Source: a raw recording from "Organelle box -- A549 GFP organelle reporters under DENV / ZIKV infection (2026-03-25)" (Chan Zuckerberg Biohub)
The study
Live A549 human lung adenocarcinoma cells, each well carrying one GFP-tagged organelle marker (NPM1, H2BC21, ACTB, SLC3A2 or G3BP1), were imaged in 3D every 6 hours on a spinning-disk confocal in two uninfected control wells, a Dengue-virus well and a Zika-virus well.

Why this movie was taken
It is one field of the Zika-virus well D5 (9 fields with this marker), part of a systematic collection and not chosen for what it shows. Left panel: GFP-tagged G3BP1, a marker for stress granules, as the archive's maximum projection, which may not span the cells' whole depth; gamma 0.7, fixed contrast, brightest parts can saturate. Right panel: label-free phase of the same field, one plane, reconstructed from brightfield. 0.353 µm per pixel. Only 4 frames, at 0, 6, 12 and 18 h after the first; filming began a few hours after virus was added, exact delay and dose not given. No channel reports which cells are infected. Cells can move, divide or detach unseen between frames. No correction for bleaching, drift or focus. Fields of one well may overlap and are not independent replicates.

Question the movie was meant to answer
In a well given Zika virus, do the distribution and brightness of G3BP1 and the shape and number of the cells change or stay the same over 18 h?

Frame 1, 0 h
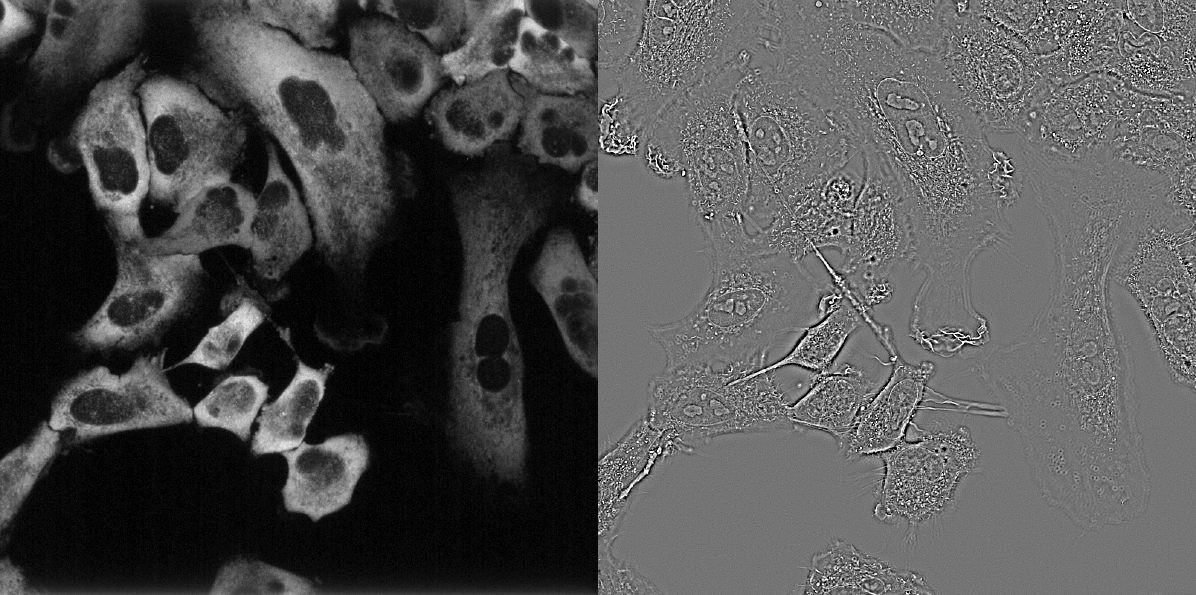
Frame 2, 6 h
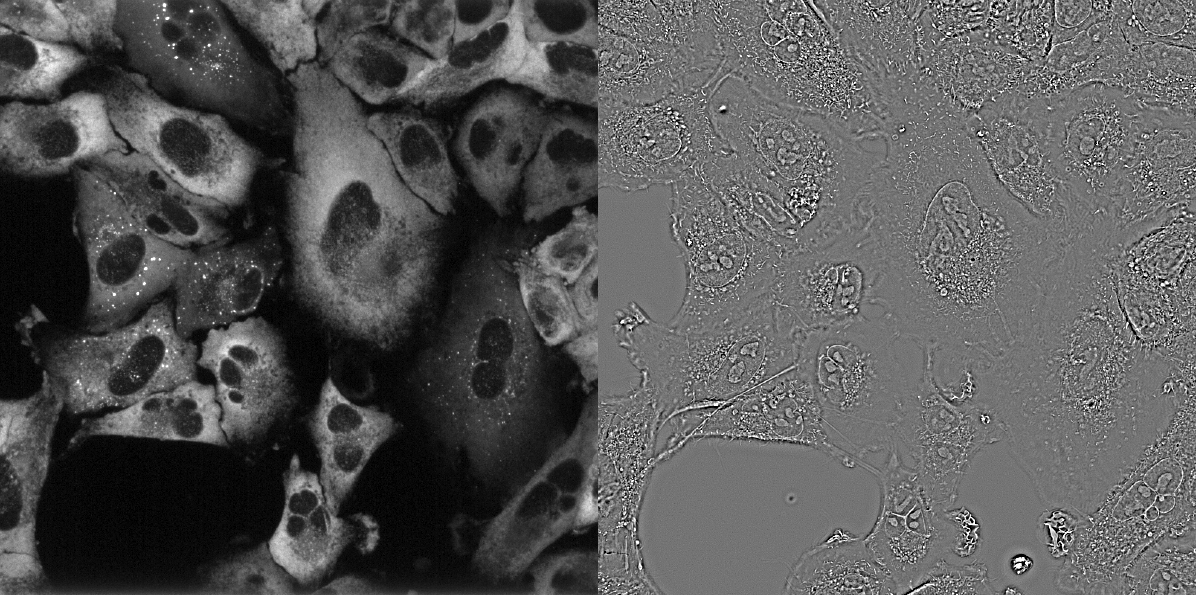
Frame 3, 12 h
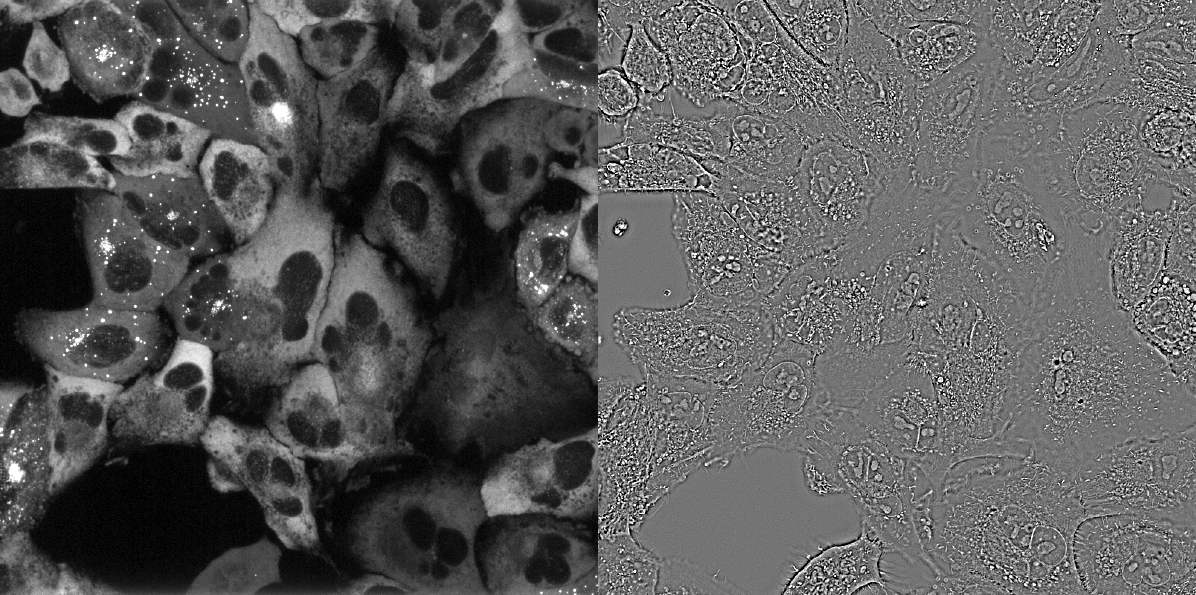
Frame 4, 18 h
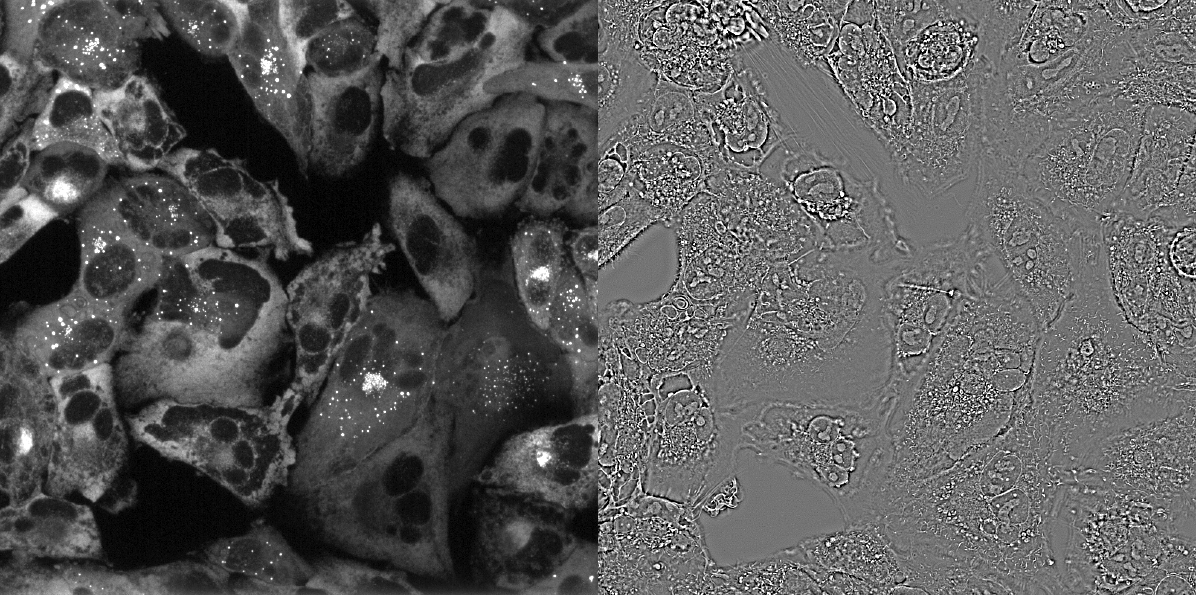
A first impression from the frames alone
Condensates and cell damage fall mostly in different cells. At 18 h the frayed cells, with large dark spaces around the nucleus, keep a fairly bright G3BP1 meshwork without large granules. Directly adjoining cells full of granules stay spread and smooth-edged. If the damage is cytopathic, two response states may coexist: cells that arrest translation and survive for now, and cells in which the virus suppresses granules and remodels ER into vacuoles. Zika suppression of granules and ER-derived vacuolation are known from other work; applying them here is inference. The separation is not absolute, since one broad granule-bearer probably retracted between 12 and 18 h. The damaged cells may also have passed through a granule phase between frames.

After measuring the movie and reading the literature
Granules and cell damage are not cleanly separate
In one Zika-well field all five clearly damaged cells lack bright G3BP1 granules by eye, but in three sister fields at least 6 of 12 damaged cells carry them, so the pattern does not hold as a rule; whether a weaker tendency exists, and which cells are infected, could not be tested.

What could not be tested comes first: no channel marks infection, translation or death, frames are 6 h apart, and damage was scored by eye, unblinded.

The first reader saw at 18 h that frayed, hollow cells lack G3BP1 granules while granule-filled neighbours look healthy. In this field that is largely what is seen: 0 of 5 clearly damaged cells have round granules by eye, and three adjoining spread cells carry 17 to 21. Two probable counter-cases share the field: a broad granule cell seems to have retracted to a refractile mass, leaving fibres, and a granule-dense edge cell is probably the later meshwork cell.

It does not hold as a rule in the three other Zika fields opened, all from the same well. By strict count 8 of 12 damaged cells have granules against 33 of 66 spread cells; over four fields 10 of 17 against 46 of 88, p=0.79. By eye I trust 6 of the 12. Correcting only the damaged cells gives 6 of 17 against 46 of 88 (p about 0.3), and 0 of 5 against 13 of 22 in the main field (p about 0.04, in the field picked for the pattern). Those numbers lean towards the reader; a looser threshold leans the other way (15 of 17 against 55 of 88, p=0.049) but counts texture. A strict separation is ruled out; a moderate tendency is not.

Individual cells show variety: plain, then granules, then foamy; granules, then blebbing; hollow and packed with granules; and one that hollowed with no granules in earlier frames. Identities across frames are inferred.

Granules rose from 8-38 to 301-385 per field in four Zika fields but stayed at 18 or fewer in two uninfected fields, where no hollow cells were seen. Both changes go with the Zika well; one well cannot show the virus is the cause.

Projection matters: granules in raised cells may be missed, and overlapping cells can lend each other granules. This could shift the counts either way.

The claim that granule cells arrest translation and survive while virus suppresses granules and vacuolates the rest is therefore unsupported. The nearest opened paper, PMC10830107, reports granules in 10% of Zika-infected A549 cells at 24 h and RNase L bodies as an alternative G3BP1 structure; vacuolating death is described in other cells. What is left beyond these is a per-cell comparison without a clear association. I put about 60% on two common, unsynchronised changes, and 20% on real mutual exclusion.

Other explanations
1. Two response states that tend to exclude each other, as first read. For: main 0/5 by eye; eye-corrected pool 6/17 vs 46/88; Zika limits arsenite-induced granules in Huh7 (PMC6613768). Against: strict count 10/17 vs 46/88, at least 6 of 12 damaged sister cells with granules, a probable granule-cell retraction in main; no infection, translation or survival readout. About 20%.
2. Sequence: granules come first and are lost as cells become foamy or collapse. For: ZIKV_3 (440,130) and probably the main left-edge cell, 2 cells. Against: the damaged main cells and ZIKV_5 (410,240) show no granules in earlier frames, though 6 h gaps could hide them. About 15% as the general rule.
3. Non-viral stress, or a projection effect. Against: neither change seen in 2 uninfected fields. For: one Zika well only; projection can hide granules in raised cells or overlay a neighbour's. About 5%.
Separate and untested: the puncta may be RNase L bodies rather than stress granules.

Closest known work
Nearest: PMC10830107 (opened, passages only): infected A549; 10% of Zika-infected cells contain SGs at 24 h, nearly all infected SG-containing cells p-eIF2α positive; A549 make RNase L bodies in response to dsRNA, generally exclusive of SGs. Same: cell line, virus, only some cells with granules. Differs: fixed cells with viral RNA stain; passages read do not relate granules to damage.
PMC13288479 (opened, passages): A549/hNPC; p-eIF2α in 30-40% of infected A549 at 24 h; G3BP1 granules in ~30% of WNV-infected cells; clustered replication vesicles delay death pathways. Differs: death is linked to aggresome-like clusters.
PMC6613768 (opened, passages): Huh7; ZIKV limits arsenite granules; 1-25% of infected untreated cells have SGs.
PMC7008361 (opened, passages): RNase L bodies, live A549 after dsRNA.
PMC5225315 (opened, passages): DENV/WNV reduce arsenite granules; no SGs in DENV-infected Huh7; cites oscillating SGs (Ruggieri 2012, not opened).
PMC9555206 (opened, passages): Zika vacuoles in neural progenitors; cites Monel 2017 (not opened) for other cells.
Left as new: only an unblinded per-cell comparison of granules with damage in live cells, here without a clear association.

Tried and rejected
First granule counter (difference of Gaussians): scored damaged meshwork as granules (15/17 damaged vs 68/88 spread, p=0.52); discarded. Ring-contrast counter at T=0.12 (all 15/17 vs 55/88, p=0.049) still counts texture; T=0.2 separates known granule cells (17-21) from plain spread cells (mostly 0-1), but ellipses include neighbours' granules. Brightness of granule vs plain spread cells reversed with threshold (0.26 vs 0.22, then 0.24 vs 0.26), no claim. Texture roughness did not give a usable damage score. Not done: blind scoring, hand outlines per cell, Dengue fields, remaining Zika fields. Hand-calculated p values are approximate.
Projection: the GFP maximum projection may not span the cell, so granules in rounded, raised cells can be missed, and overlapping cells can lend granules to each other, e.g. at ZIKV_3 (440,130). Phase is one plane. Either could create or erase part of the association. The excerpt of one field and one time point did contribute to the tidy pattern.

